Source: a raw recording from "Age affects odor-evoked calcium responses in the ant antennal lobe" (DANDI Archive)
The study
The authors image odour-evoked calcium signals in the antennal lobe of living clonal raider ants (Ooceraea biroi), asking whether odour coding differs between young, nurse-like ants (about two weeks old) and older, forager-like ants (about two months old). Stimuli were five general odorants, two alarm pheromones or paraffin oil solvent.

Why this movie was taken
It is one of many recordings in that collection, not chosen for what it shows. A 16-day-old worker (line B; ie1-DsRed, ObirOrco-QF2, 15xQUAS-GCaMP6s) received 48% ethanol, triggered from 2.4 to 7.4 s. GCaMP6s reports calcium in Orco-positive olfactory sensory axons in the glomeruli. Right antennal lobe; up lateral, right anterior, though the picture may be rotated or mirrored. Top row: mean of 4 planes 25-70 µm deep; bottom: 4 planes 85-130 µm deep. Left: fluorescence, contrast set per row. Right: dF/F against the first 3 volumes (dark grey no change, brighter a rise, black a fall). Two-photon, 40 volumes 1.21 s apart, 0-47.18 s; 0.385 µm per pixel. Only 8 of 33 planes are used, so some glomeruli are missed. Planes are aligned in x and y only: depth shifts can cause flicker or lobe-wide mottling, and bleaching slow dimming.

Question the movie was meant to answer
Does calcium in the sensory axons change around the ethanol stimulus, and if so where, when and in which direction?

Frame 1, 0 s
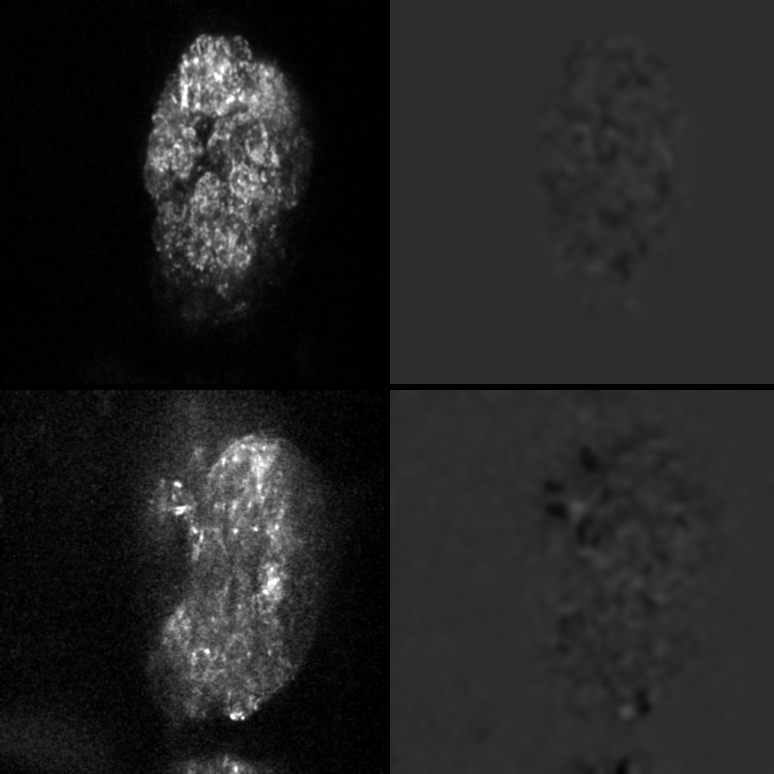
This antennal lobe is the first relay for smell in the ant brain, and the signal comes from the terminals of olfactory sensory neurons whose cell bodies lie in the antenna. When an odorant opens a receptor–Orco channel, the neuron depolarises and fires, and calcium enters its terminals through voltage-gated channels, brightening GCaMP6s. In insects, axons sharing a receptor typically converge on one glomerulus, so an odour is read as a set of active glomeruli, passed to projection neurons and shaped by local interneurons that this reporter does not show. Ethanol, a small volatile general odorant, will test which axons respond.

The lobe is now at rest, before the stimulus. In the shallower planes the terminals fill closely packed, rounded glomeruli with granular signal; the dark clefts between them are probably tissue without labelled axons. Deeper, streaks through the lobe's core are probably axon bundles on their way to glomeruli. This resting brightness reflects reporter amount as well as calcium, so brighter glomeruli are not necessarily more active. The dF/F shows only weak mottling and no glomerulus-shaped rise, as expected for a volume inside its own baseline; the adjacent dark and light spots at the deep lobe's edge suggest slight tissue movement.

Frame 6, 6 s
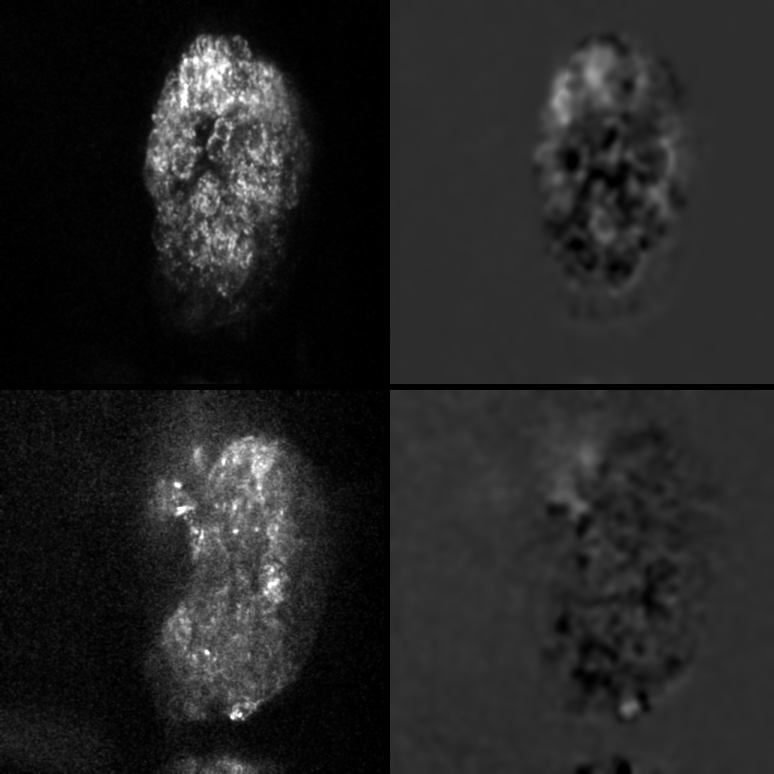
A small set of olfactory sensory terminals at the lateral end of the shallow lobe begins to respond to ethanol. GCaMP6s there is near baseline at 5 s, apart from a faint rise of about 12% in one patch, then jumps within one volume to 50-60% above rest in two patches of similar strength, one on the posterior margin and one beside it; a third, toward the anterior side, rises about half as much. Smooth, weaker brightening also starts beneath them in the deep lobe. The same patches rise in a repeat ethanol trial on this ant but not in its paraffin-oil trial, so a subset of receptor types has very likely been driven to fire. The lag of about 2-4 s after the trigger may include vapour travelling to the antenna.

The lobe has also shifted, probably in depth: grain and glomerular outlines in the shallow planes have changed, and a small rounded outline beside the central cleft is now clearer. The patchy falls through the middle and medial lobe were already present at 4-5 s, with a weaker version at 1 s before the odour, so they do not show inhibition. Fainter rises of about 15-20% along both margins and at a small medial spot also recur in the repeat trial; they could be weak responses or displacement that accompanies the odour.

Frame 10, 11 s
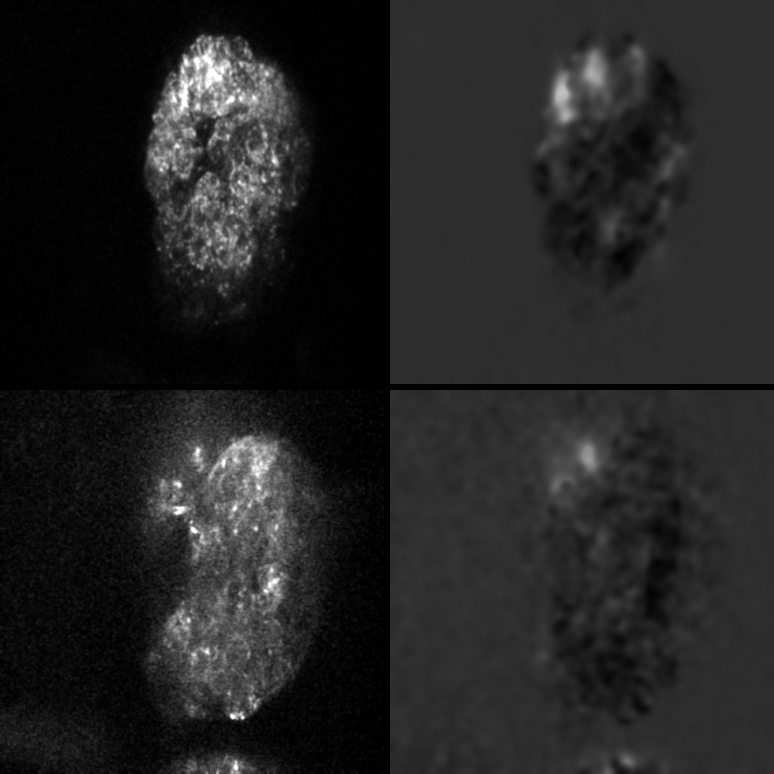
Sensory terminals at the lateral end of the lobe pass through the peak of the ethanol response and start to recover. Calcium climbed to about 90% above rest in the posterior-margin focus and nearly 80% in its neighbour at 8-10 s, one to two seconds after the trigger ended, while a third focus toward the anterior side stayed near 20-25%. By 11 s the neighbour has already lost about a fifth of its rise and the posterior focus about a tenth. The posterior focus now shows two adjoining parts roughly 8 µm apart, so it may be one glomerulus with uneven terminals or two. Either way only a few glomeruli, and so probably a few receptor types, are strongly driven.

Below them, deep signal rises at nearby positions and peaks at about the same time; it could be the same glomeruli extending down, or out-of-focus light.

Movement explains this poorly: the coarse central mottling softened by 10 s and the small outline beside the cleft faded, yet the foci kept their places. Their persistence 3.5 s after the trigger ended could reflect lingering vapour, continued firing or slow GCaMP6s decay. The diffuse fall elsewhere, including the deep anterior edge, also occurs in this ant's paraffin-oil trial, so it does not establish inhibition.

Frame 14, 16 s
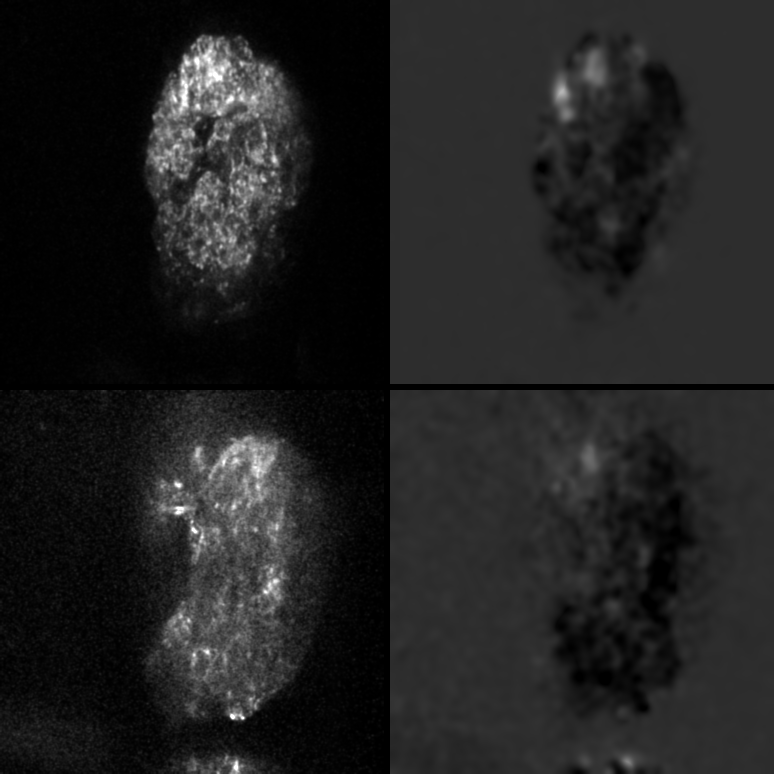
The ethanol response is declining, as calcium in the lateral sensory terminals falls back because entry has dropped below clearance. The two main shallow foci stay in the same places and dim steadily through the interval, the neighbour faster: by 16 s it keeps less than half of its peak rise, the posterior focus about 60%. The weaker anterior focus is nearly lost. Below them, the main deep focus also weakens and its posterior partner almost disappears. This parallel fading fits shared glomeruli or out-of-focus light, and no new glomerulus has joined.

The main foci still exceed baseline by about 35-55% some 8.5 s after the trigger ended. GCaMP6s usually decays over one to a few seconds, so slow sensor decay alone probably cannot explain this. Lingering vapour or continued firing is possible; so is release from internal stores, since in fly sensory terminals a 5 s odour adds a delayed, store-dependent calcium component (PMC3226658).

The fall across the rest of the lobe has deepened, especially deep in the medial half and along the anterior edge. A paraffin-oil trial on this ant dims to a similar extent by the same time, so bleaching and depth shift remain likelier than inhibition. They may also exaggerate the foci's decline.

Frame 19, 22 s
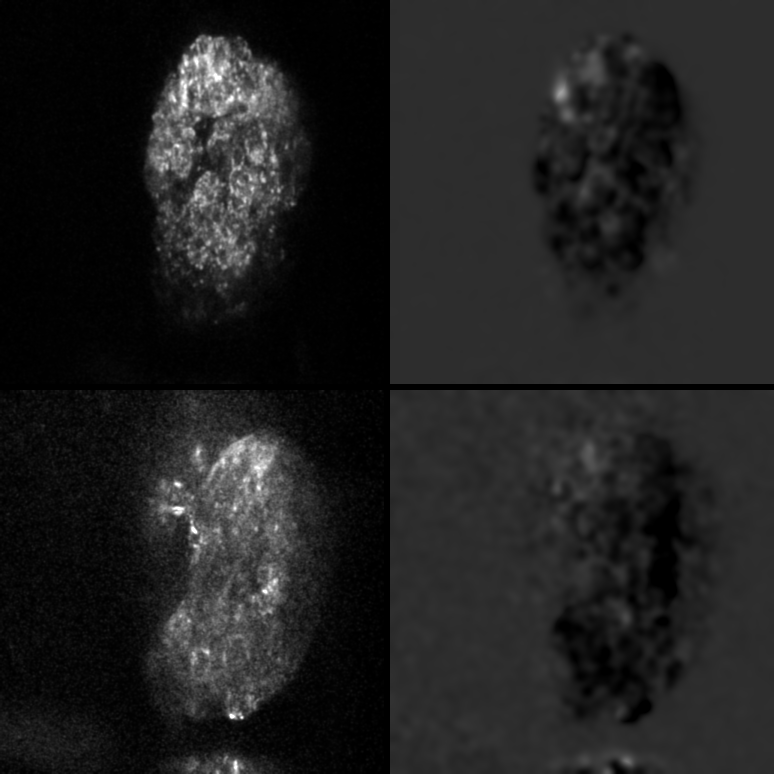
The ethanol response is shrinking toward a single lasting site, as calcium falls unevenly among the activated sensory terminals. The shallow focus on the posterior margin stops falling and holds at about 45% above baseline, half its peak, from 17 to 22 s, about 10-15 s after the trigger ended. Its neighbour meanwhile keeps dropping, to about 18%, a quarter of its peak. The main deep focus, which lies beneath that neighbour, is also weak, though it flickers.

The same difference, with a similar pause, appears in a repeat ethanol trial on this ant, so it is probably a property of these terminals rather than an accident of movement. The receptor neurons feeding the posterior focus may be more sensitive to residual vapour, stop firing more slowly, or clear terminal calcium more slowly. In flies too, sensory-axon calcium can outlast an odour in some glomeruli and not others (PMC5960692).

The fall along the deep anterior edge has become stronger and more continuous. The deep lobe's outline and the texture around its anterior bright cluster have changed with it, so those axons have probably shifted relative to the imaging planes. The same edge dims with paraffin oil alone, so inhibition is not supported. No new glomerulus-shaped rise persists.

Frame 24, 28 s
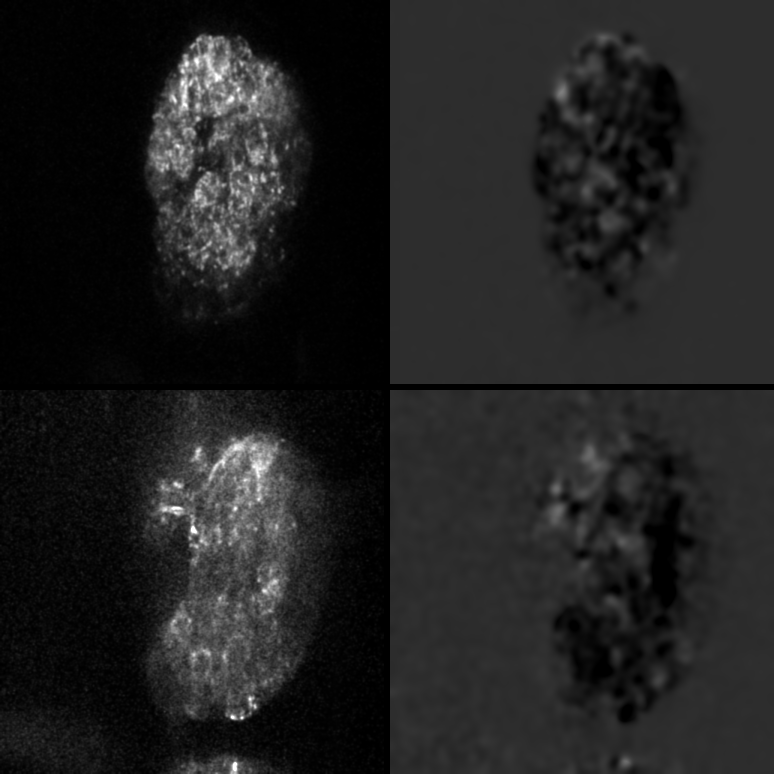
Calcium in the last clearly active sensory terminals begins to fall again. The posterior-margin focus declines gradually from 23 s to about 30% above baseline by 28 s, a third of its peak, about 20 s after the trigger ended; its neighbour is back near baseline. The slow tail suggests that residual firing or calcium in these axons clears over tens of seconds.

The deep lobe behaves differently. The old lateral focus steps up at 23 s, to a level it had touched briefly at 19 s, and then holds, while labelled fibres on the posterior side climb slowly. A second wave of firing is possible, but a shift in depth is likelier: the fibres form a transverse streak that gradually extends posteriorly, bright and dark patches sit side by side among them, and the deep lobe's resting texture drifts steadily away from its starting pattern. The shallow neighbour above the deep focus did not recover, which weakens the shared-source reading unless movement has masked it.

Small central and medial patches in the shallow lobe, one of them rounded, emerge within coarser mottling, so they are not convincing late responses. The deep anterior-edge fall persists without evidence of inhibition.

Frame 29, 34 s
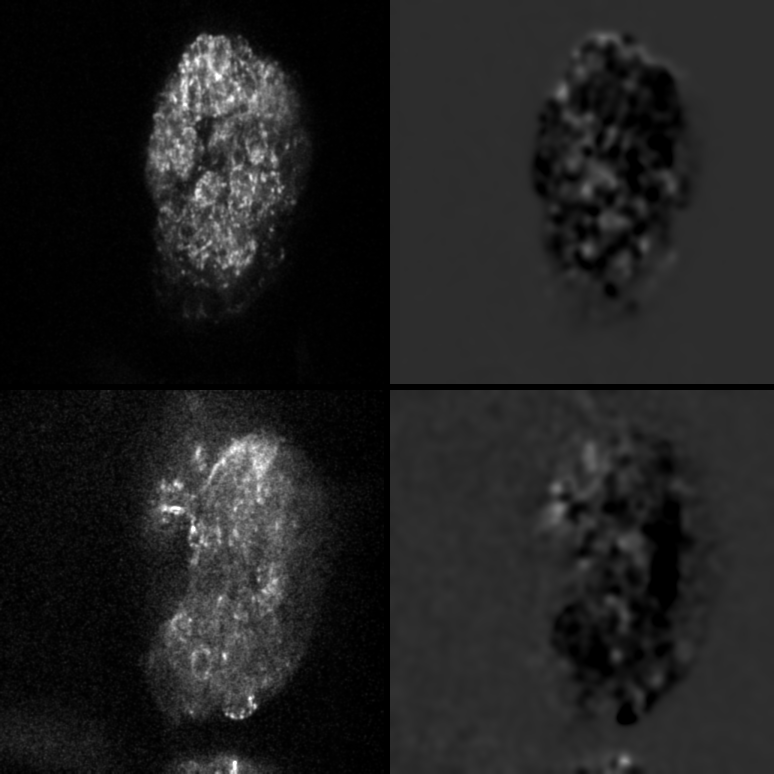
The sensory axons show no new odour response, and the ethanol-driven signal survives only as a slow tail. The shallow posterior-margin focus dims slightly to about 25% above baseline, a quarter of its peak and about 26 s after the trigger ended, so any remaining firing or stored calcium in those axons is falling slowly.

The deep lateral patch stays above baseline and flickers, while the posterior fibres go on climbing unevenly, from about 25% to 30-40% above baseline. A rise that keeps growing long after the odour, while the fibres' streak lengthens posteriorly, favours a lasting change in which tissue is sampled, although sustained firing cannot be excluded.

Continuing depth drift is supported by resting anatomy: a ring-like glomerular outline in the deep medial lobe and another at its medial tip have become clearer, while shallow outlines beside the cleft have sharpened. The central and medial patches, and the anterior-edge fall, persist within this altered texture, so they establish neither late excitation nor inhibition.

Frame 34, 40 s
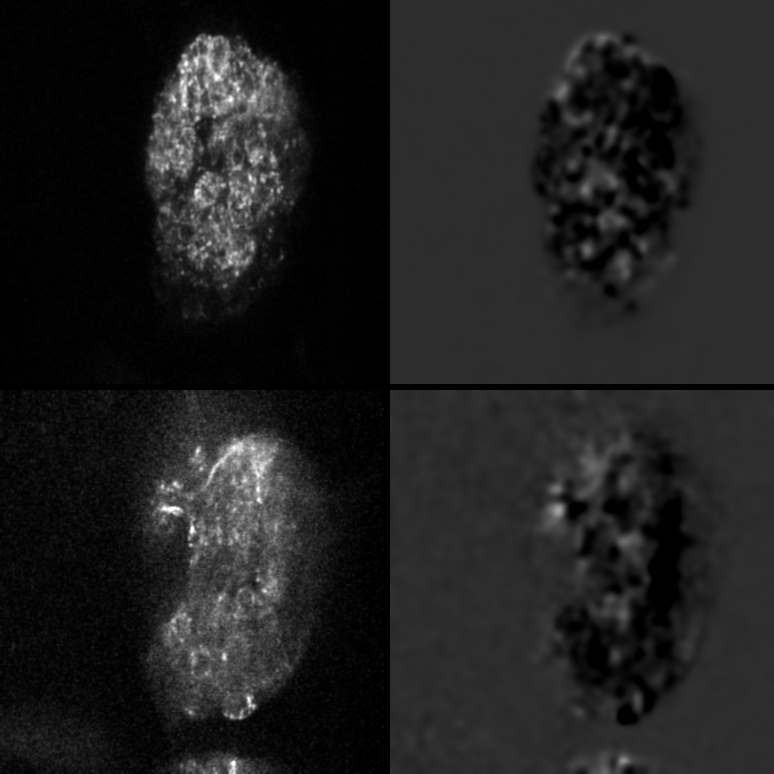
The sensory terminals remain in their late state, with no new odour response about 32 s after the trigger ended. The posterior-margin focus in the shallow lobe stays at about 20-25% above baseline, little changed since 34 s. Calcium left over from the odour should keep falling, so part of this near-plateau could be an offset from tissue movement; weak firing or slow calcium clearance in those axons cannot be ruled out.

In the deep lobe, slow drift still seems to bring different axons into the sampled planes. A thin labelled fibre within the lateral bright cluster and the curved bundle along its posterior side grow more distinct, while the medial ring-like outline fades and another appears anterior and lateral to it. The posterior fibres level off at about 40% above baseline. The raised signal in the deep lateral patch flickers and spreads a little by 40 s alongside these anatomical changes, so it is not convincing renewed activity. The persistent anterior-edge fall likewise gives no new evidence of inhibition.

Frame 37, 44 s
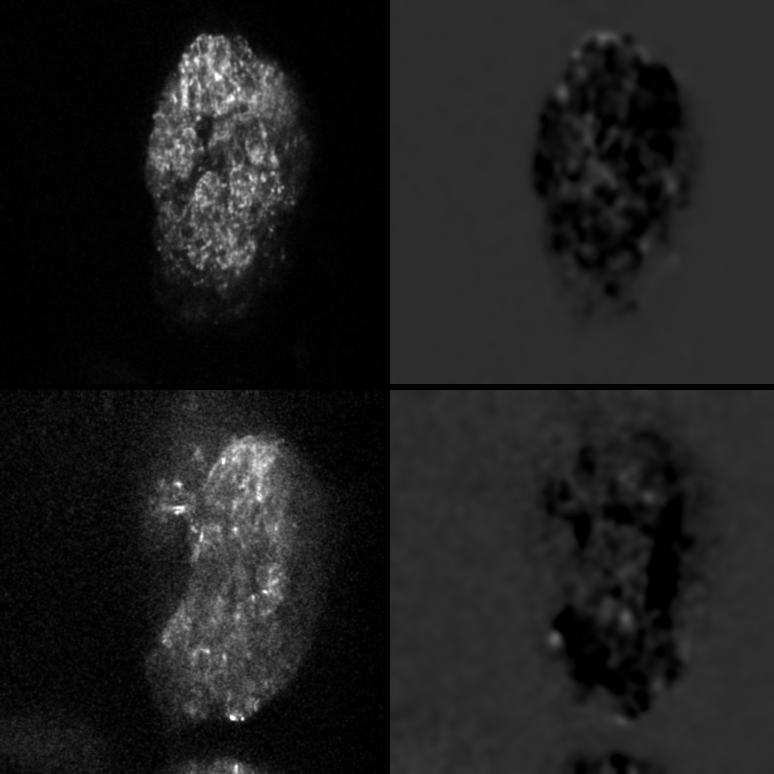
The lobe moves abruptly between 42 and 44 s, back toward its starting position, and the sensory axons show no new odour response. From 40 to 42 s the deep lateral patch and posterior fibres stay raised; within the next volume both drop below baseline. GCaMP6s would normally decay more gradually, and resting anatomy changes at the same moment: the curved posterior bundle and the ring-like medial outline largely disappear, the posterior fibres shorten, the rounded shallow outline beside the cleft merges with its surroundings, and both depths come to resemble the opening frames more than they did just before.

The deep rise that had built up since 23 s thus vanishes when the early tissue returns to the sampled depths, which strongly favours displacement over sustained firing. The deepened medial fall, with a small new rise at its posterior edge, fits displaced labelled axons rather than inhibition paired with excitation.

The shallow posterior-margin spot falls from about 23% at 40 s to 16% just before the jump and about 9% after it, so part of its late signal was probably displacement too. It still stands out from the dimmed lobe around it, so slight residual calcium about 36 s after the trigger ended is possible but unproven.

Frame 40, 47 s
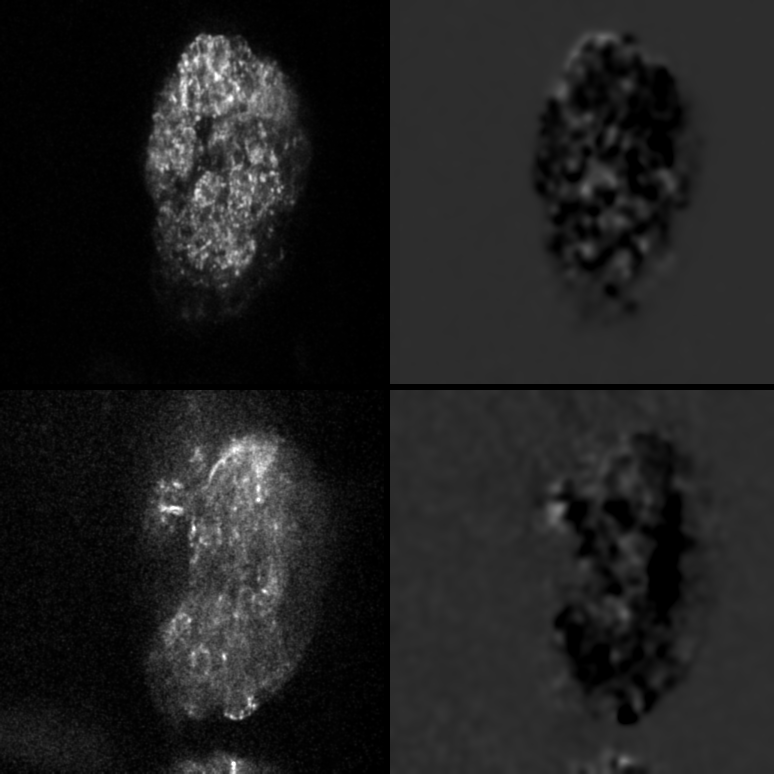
The sensory axons end the recording without a new odour response, while the lobe returns most of the way to the position it had drifted to before the 42-44 s jump. In the deep lobe, the curved posterior bundle and medial ring-like outlines reappear from 45 s and sharpen by 47 s. Over the same volumes, the labelled posterior fibres climb from below baseline to about 30% above it, and the small medial rise at the posterior edge fades. Signals that vanish and return with the resting anatomy are best explained by axons moving through the sampled depths, although some firing cannot be excluded. The deep lateral patch recovers only to about baseline. The shallow central patch strengthens as a rounded outline beside the cleft re-emerges, so it too is probably displacement.

The posterior-margin spot, at about 10-15% above baseline, leaves residual calcium unproven. Overall, the convincing ethanol response is the lateral calcium rise that began near 6 s, peaked at 8-10 s, was already declining by 11 s, and by 28 s had ended in the neighbour focus but not fully in the posterior one. The anterior-edge fall persists, but it also occurs with paraffin oil alone, and movement and bleaching prevent reading it as inhibition.

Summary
Olfactory sensory neurons carry odour information from the antenna into antennal-lobe glomeruli. Receptor–Orco channel opening makes them fire, and calcium entering their terminals brightens GCaMP6s. In insects, axons sharing a receptor typically converge on one glomerulus, so activity at a particular place suggests particular receptor types.

At rest (0 s), labelled terminals filled the shallow glomeruli, with probable axon bundles deeper. Near 6 s, calcium jumped by 50-60% in terminals at the lateral end of the lobe. Two main shallow foci peaked at 8-10 s, about 90% and 80% above rest, with a weaker anterior one and nearby deep signal that may be the same glomeruli or out-of-focus light. Both were falling by 11 s. The neighbour was near baseline by 28 s, whereas the posterior-margin focus paused at half its peak from 17 to 23 s and still held a third at 28 s.

From 23 s, deep signals rose, mostly slowly, as the tissue drifted. They collapsed when the lobe jumped back toward its starting position at 42–44 s and partly returned with the drifted anatomy by 47 s. These are best explained by axons moving through the sampled depths.

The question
Yes for a rise; a decrease cannot be established. Calcium very likely rises in a small set of sensory terminals at the lateral end of the lobe. It starts near 6 s, during the stimulus, peaks at 8-10 s, just after the trigger ended, and declines from about 10-11 s, with a slow tail in one focus. The 0, 6 and 8-10 s frames show this best; 16 and 28 s show the decay. A repeat ethanol trial on the same ant raised the same shallow sites, and a paraffin-oil trial did not, so solvent or air flow alone is an unlikely cause. Two other young ants given ethanol also brightened laterally, though less sharply and with different deep signals.

The anterior-edge and medial falls grow while anatomy shifts and the lobe dims; the paraffin-oil trial darkens at the deep anterior edge too, so neither is evidence of inhibition. Selectivity for ethanol over other odours is untested here, and the unused planes could hide other responses. Fainter rises of about 15-20% at the margins and a medial spot recur in the repeat trial but could be displacement.

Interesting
1. The posterior-margin focus outlasts its neighbour, and does so again in the repeat trial. Its receptor neurons may be more sensitive to residual vapour, adapt more slowly, or release calcium from internal stores, as fly terminals do after a 5 s odour (PMC3226658). Confidence is fairly high for the difference, low for the cause. Repeated pulses of varied length and concentration, with vapour measured at the antenna and store release blocked, would test this.

2. The active terminals cluster laterally. Receptors responding to small alcohols may project to neighbouring glomeruli, or one broad glomerulus may contain several foci. The two main foci lie about 14 µm apart and decay differently, which favours separate glomeruli. Confidence is high for clustering, low for glomerulus number. All 33 planes, registered in depth, with other alcohols and a humidity control, would separate these possibilities.

3. The deep anterior edge dims progressively, from about 6 s to 47 s. Suppressed resting firing in some axons is possible, but displacement of the bright cluster there, plus bleaching, is likelier, because the same edge dims without odour. Confidence in inhibition is very low. A calcium-insensitive fluorophore in the same axons would separate these; antennal recordings could then test for reduced firing.

